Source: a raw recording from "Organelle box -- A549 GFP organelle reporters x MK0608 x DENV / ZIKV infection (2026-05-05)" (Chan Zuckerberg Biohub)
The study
Live A549 human lung adenocarcinoma cells, each well with one GFP organelle marker and one mCherry virus reporter, are imaged with or without dengue or Zika virus, and with MK-0608 (an inhibitor of viral genome replication) or its solvent DMSO.

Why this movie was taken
It is one field of well G3, uninfected, with 30 µM MK-0608: a drug-only control to compare with uninfected DMSO (G2) and Zika plus DMSO (G4). Fields of one well may overlap and are not independent replicates; nobody chose this one for what it shows. Top left: GFP-G3BP1, a stress-granule marker (maximum projection, perhaps not the cells' whole depth). Top right: label-free phase, one plane. Bottom left: mCherry pAL17, a Zika translocation sensor; from general knowledge, such sensors sit in the endoplasmic reticulum and move into the nucleus once cut by the viral protease. Bottom right: merge, GFP green, mCherry magenta. Spinning-disk confocal, 0.353 µm per pixel, gamma 0.7, fixed contrast; the brightest parts can saturate. Only 4 frames, at 0, 6, 12 and 18 h after the first, so cells can move, divide or detach unseen. No correction for bleaching, drift or focus.

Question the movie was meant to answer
In uninfected cells given MK-0608, how are G3BP1 and the sensor distributed, and do they, cell number or cell shape change over 18 h?

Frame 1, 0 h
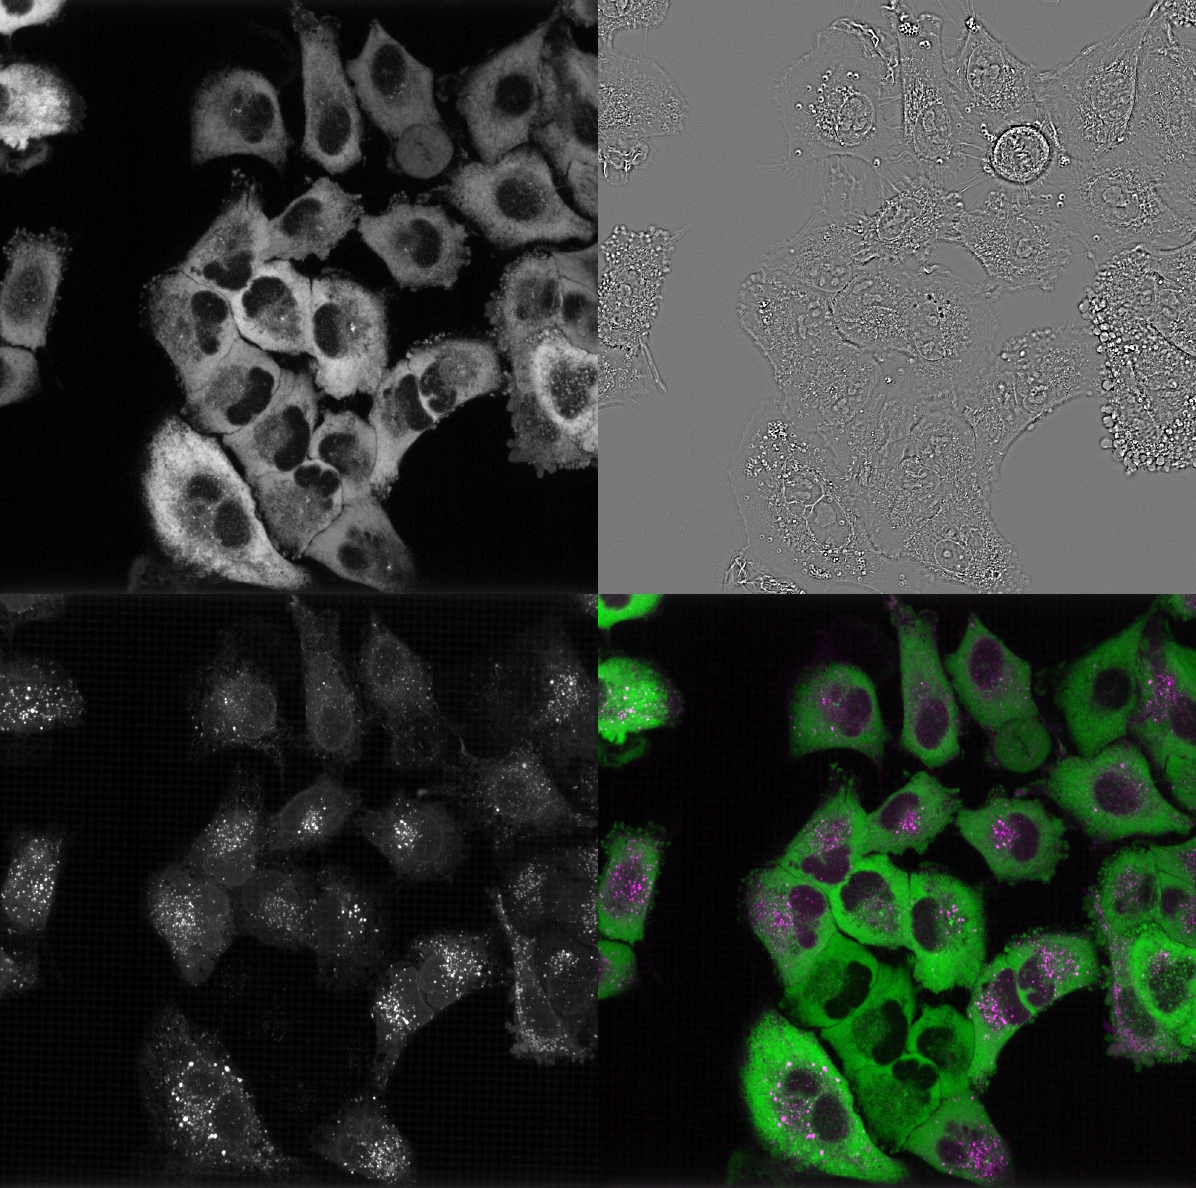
These A549 lung carcinoma cells are uninfected, so MK-0608, a nucleoside analogue whose triphosphate blocks the viral RNA polymerase [PMC4862633], has no viral target here; the well tests whether the drug itself disturbs the host. G3BP1 is an RNA-binding protein that is normally dispersed in the cytoplasm. When translation initiation stalls and untranslated mRNA accumulates, it condenses with that RNA into stress granules. The sensor should stay on ER membranes unless a viral protease cuts it.

At this point the cells look largely unstressed by the G3BP1 criterion: it fills the cytoplasm and is mostly kept out of the nuclei, with only sparse small dots in some cells, too few to indicate a general granule response. Its level varies between cells, probably from unequal expression. The sensor forms perinuclear puncta over a faint cytoplasmic haze. Nuclei of expressing cells carry a faint even signal, about as strong as that haze and well above nuclei of sensor-poor cells; light from cytoplasm above and below, or a little free reporter, could explain it. The sensor is not enriched there, as expected without protease. The puncta may be lysosomes, where mCherry resists degradation, or aggregates. Several cells in the central cluster show almost no sensor and could not report cleavage.

Many nuclei are indented or lobed, and one large vacuolated cell appears binucleate. A rounded cell with G3BP1 throughout and a thin dark bar across it is probably in metaphase. Cells at the right edge carry many bleb-like protrusions; uninfected DMSO cells also have beaded free edges, so these are not a drug signature, and their health cannot be told from one frame.

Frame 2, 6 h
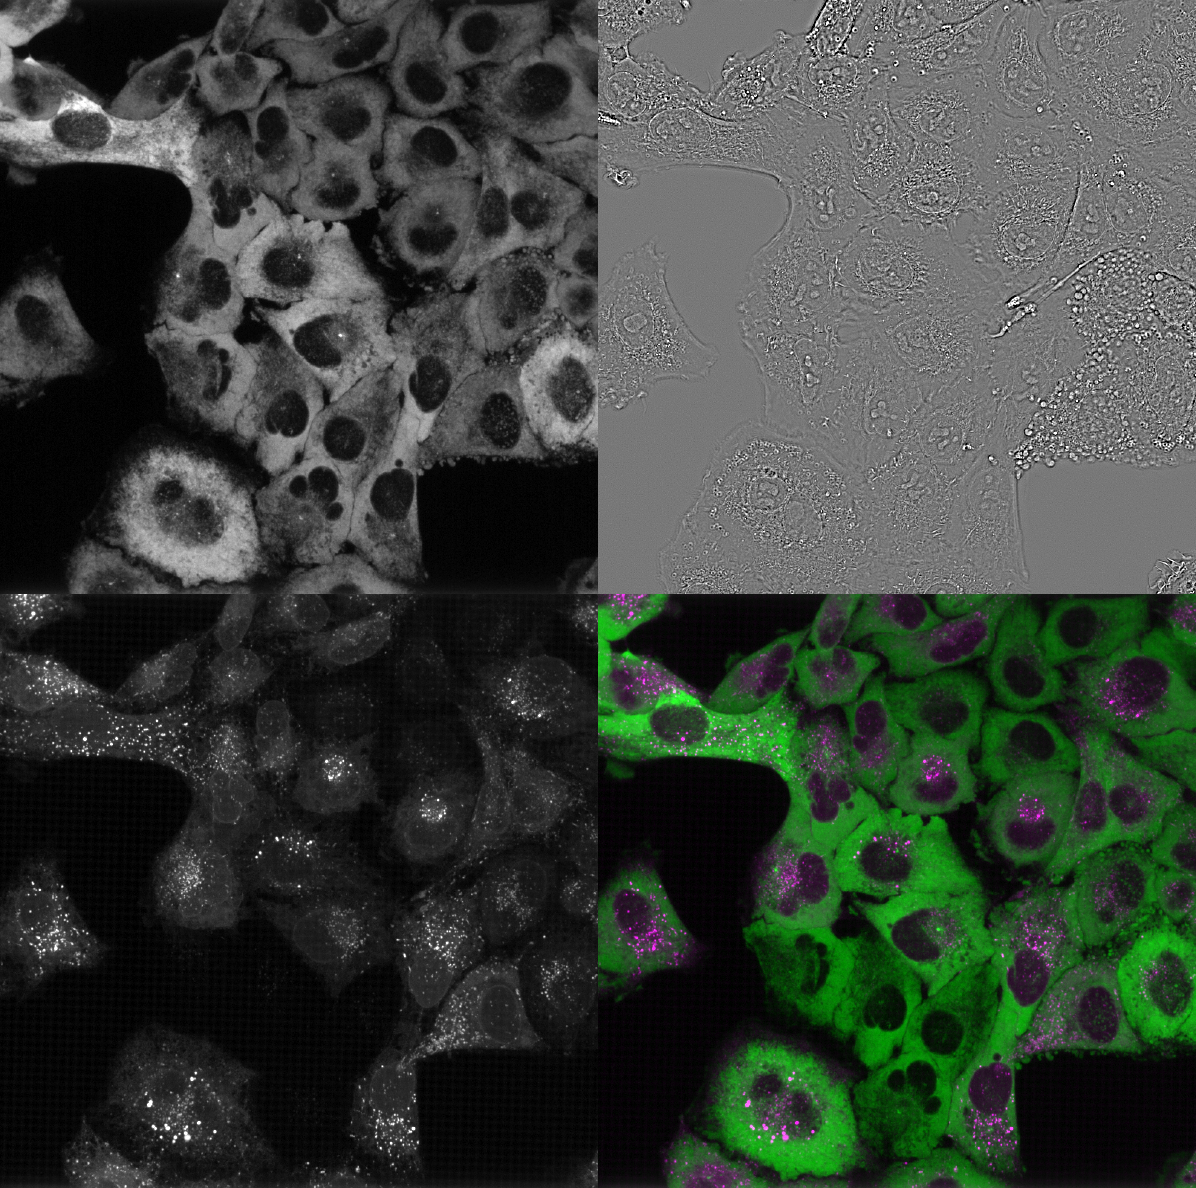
The cells are spreading, moving and closing gaps rather than shutting down, so the drug shows no obvious acute toxicity here. Cells rise from about 32 to about 42 by eye, the space between the central cluster and the upper cells has largely filled, and the central cells look flatter. Division probably contributes, since the rounded mitotic cell is gone, but its daughters cannot be identified. At a doubling time near 24 h, as reported for A549 [PMC7781920], division would add roughly a fifth in six hours, so migration into the field probably supplies part of the gain. One strongly expressing cell stretches along a smooth concave margin, consistent with tension at a free edge.

G3BP1 stays diffuse, with only an isolated juxtanuclear dot in some cells, arguing against a widespread stress-granule response. It does not prove that translation is normal: cycloheximide, for example, blocks translation yet suppresses granules [PMC10824102]. The sensor remains in perinuclear puncta, with nuclei no brighter than the surrounding haze, and some central cells still lack it.

Lobed nuclei persist, and one cell's nucleus now appears as several separate rounded bodies. Bleb-like protrusions continue at the right, yet those cells remain attached and hold G3BP1, weakening the idea that they were about to die.

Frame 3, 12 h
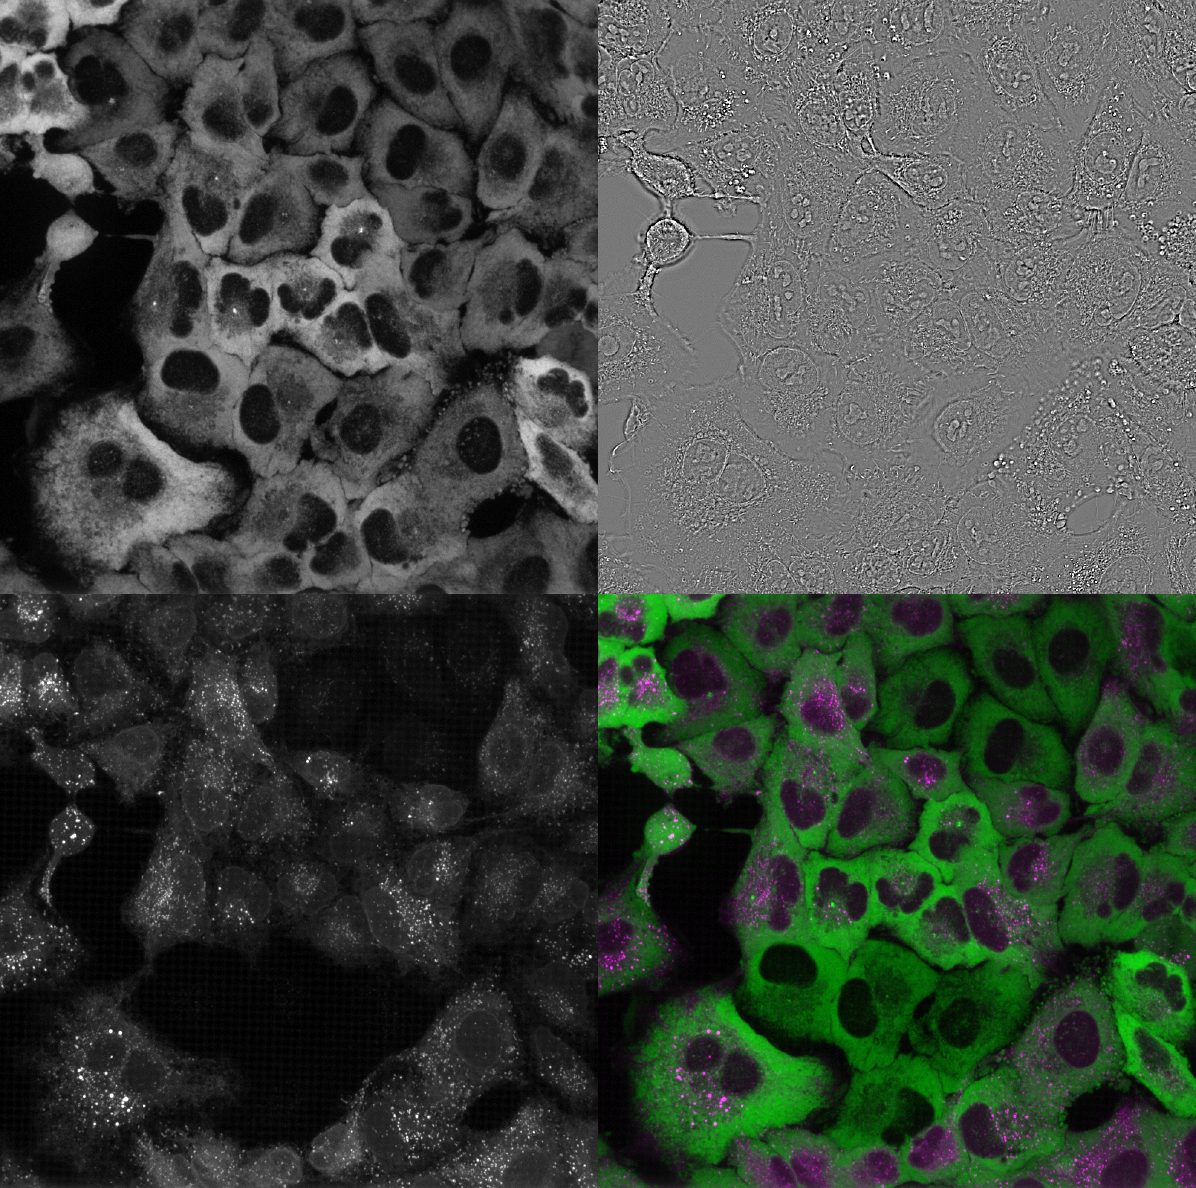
The cells continue to close the sheet instead of succumbing to the drug. They have covered most of the open space at the lower right, leaving one small hole, and the left gap has narrowed. Movement clearly contributes. Division probably does too: a rounded-up cell at the right edge has G3BP1 throughout, a small irregular dark bar and no visible nuclear outline, so it is probably in mitosis, though no division can be followed across six hours.

At the left gap, the stretched cell is no longer recognizable. Two compact, G3BP1-filled bodies sit there, joined by a thin bridge and tethered to neighbours by fine strands. They share that cell's unusually high G3BP1 level, far above the immediate neighbours, and its large sensor puncta, so they probably derive from it. They could be daughters finishing cytokinesis or one cell retracting under tension.

G3BP1 remains diffuse. Several central cells carry one or two bright dots in the notch of an indented nucleus, a site that suggests the centrosomal region or a small aggregate more than scattered stress granules. The sensor stays punctate, with nuclei no brighter than the haze, and a sensor-poor patch persists.

Lobed nuclei are common, but uninfected DMSO cells have them too, so they need not reflect MK-0608. The large cell remains binucleate, its nuclei now pressed together. The blebby cells still hold the sheet, and their blebs are fewer, lying mainly along edges that face gaps.

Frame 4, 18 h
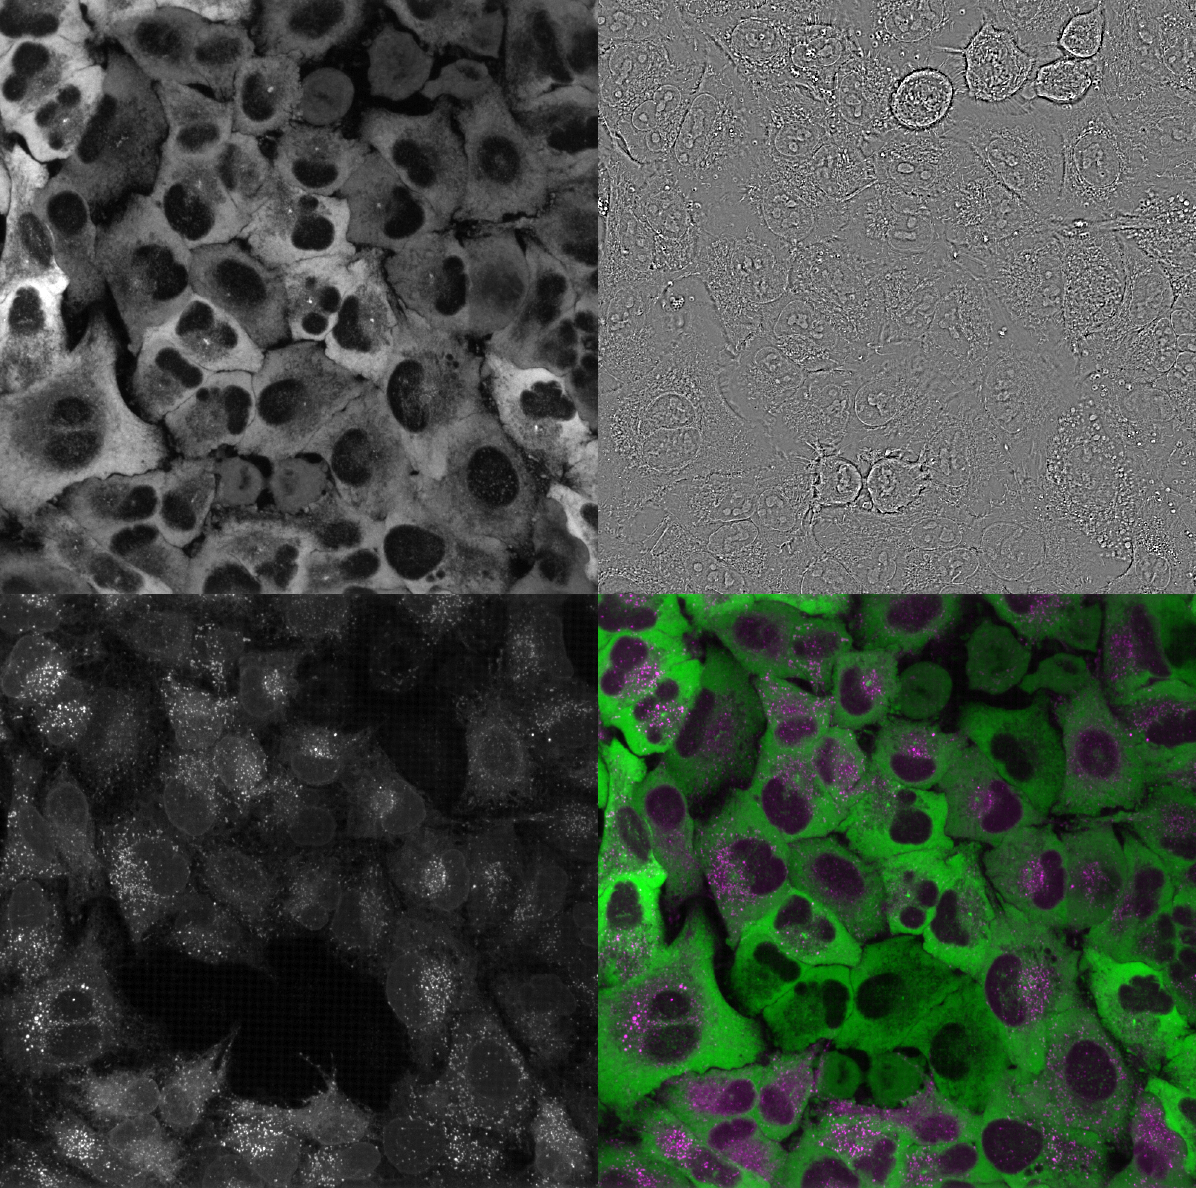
The population is still entering mitosis under MK-0608 while closing the sheet, so the drug causes no general arrest here. In the lower centre, two rounded cells touch, held by fine retraction fibres, each with G3BP1 throughout and a small dark central mass; they are probably sisters in telophase. Near the top, a round cell crossed by a short dark bar is probably in metaphase; a less round neighbour and a compact pair look mitotic or newly divided. The DMSO fields also contain rounded cells, but a division rate needs denser imaging of both wells.

Several of these rounded cells lie in sensor-poor patches, which therefore probably hold related cells with inherited low expression. Elsewhere the sensor stays in juxtanuclear puncta with faint nuclear rims, consistent with nuclear-envelope ER. The faint signal over nuclei is still no brighter than the surrounding haze, so nothing suggests cleavage.

Spread, G3BP1-rich cells now occupy most of the left gap. The bridged bodies may have respread there, but cannot be traced. The large cell's two nuclei still abut, and it has not divided. Blebs are now sparse at the right, where cells have closed the gaps, suggesting that blebbing accompanied exposed edges rather than death. G3BP1 remains diffuse with single juxtanuclear dots, so no stress-granule response appeared at any sampled time, though lobed and fragmented nuclei persist.

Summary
A549 cells spread, crawl into free space and divide, and G3BP1 stays dispersed, as in cells without a stress-granule response; translation itself was not measured. MK-0608 has no viral polymerase to block here, so any effect would be on the host. At 0 h the cells form a loose cluster with wide gaps, and one rounded cell is probably in metaphase. By 6 h they have joined into a more continuous sheet, and by 12 h only a gap at the left and a small hole remain, while a cell at the right edge is probably in mitosis. By 18 h the sheet is nearly closed, and several rounded cells, including a probable metaphase and a touching pair that are probably sisters in telophase, show that mitotic entry continues. Migration and division probably both add cells, in unknown proportion. Throughout, G3BP1 fills the cytoplasm and is largely kept out of interphase nuclei. The sensor stays in perinuclear puncta over a faint haze that is about equally strong over nuclei. Some cells show almost none of it.

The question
The movie answers this partly. Across all four frames, G3BP1 stays diffuse with sparse dots that do not increase, and the sensor never becomes enriched in nuclei of the cells that express it, so neither changes its basic distribution. Its puncta dim modestly, as they also do in two uninfected DMSO fields, so bleaching or growth may explain this. Sensor-poor cells cannot report. Cell number roughly doubles, from about 32 to about 62 by eye; a 24 h doubling time [PMC7781920] would give about 54, so division could supply most of the gain, with inward migration adding to it. The cells become more crowded and form a nearly confluent sheet. There is no obvious death or general mitotic arrest. The two DMSO fields likewise fill in and show diffuse G3BP1, lobed nuclei, beaded free edges and unfilled nuclei, so nothing seen here needs a drug effect. The readouts work: in a Zika plus DMSO field the sensor fills many nuclei and bright G3BP1 granules multiply by 12 to 18 h. Granules can still form and dissolve between frames six hours apart, and a modest slowing of division would be missed.

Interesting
1. Lobed or fragmented nuclei occur in every frame, often with a bright G3BP1 dot in the notch (clearest at 12 h). Both occur in DMSO too, so they are probably features of this cell line. Centrosomal microtubules may indent the nucleus, or mitotic errors may leave it fragmented. The association is visible, but the cause is a guess. Centrosome and lamin staining would test it; poly(A) RNA and eIF3 staining would show whether the dots are stress granules.

2. Sensor-poor cells lie in contiguous patches, and by 18 h these include the probable sister pair. Inherited silencing or loss of the reporter is likely, though the cells were not tracked. Frequent imaging with lineage tracking, then sorting and reporter DNA and mRNA measurement, would test this.

3. A large, apparently binucleate cell persists at all times, its nuclei abutting by 12 h, without visible division. It could follow failed cytokinesis or fusion, then arrest. I am fairly confident it is the same cell, but not of its origin. A DMSO field holds a similar large binucleate cell, so the drug is not needed to produce one. DNA content, p21 and senescence staining would help.

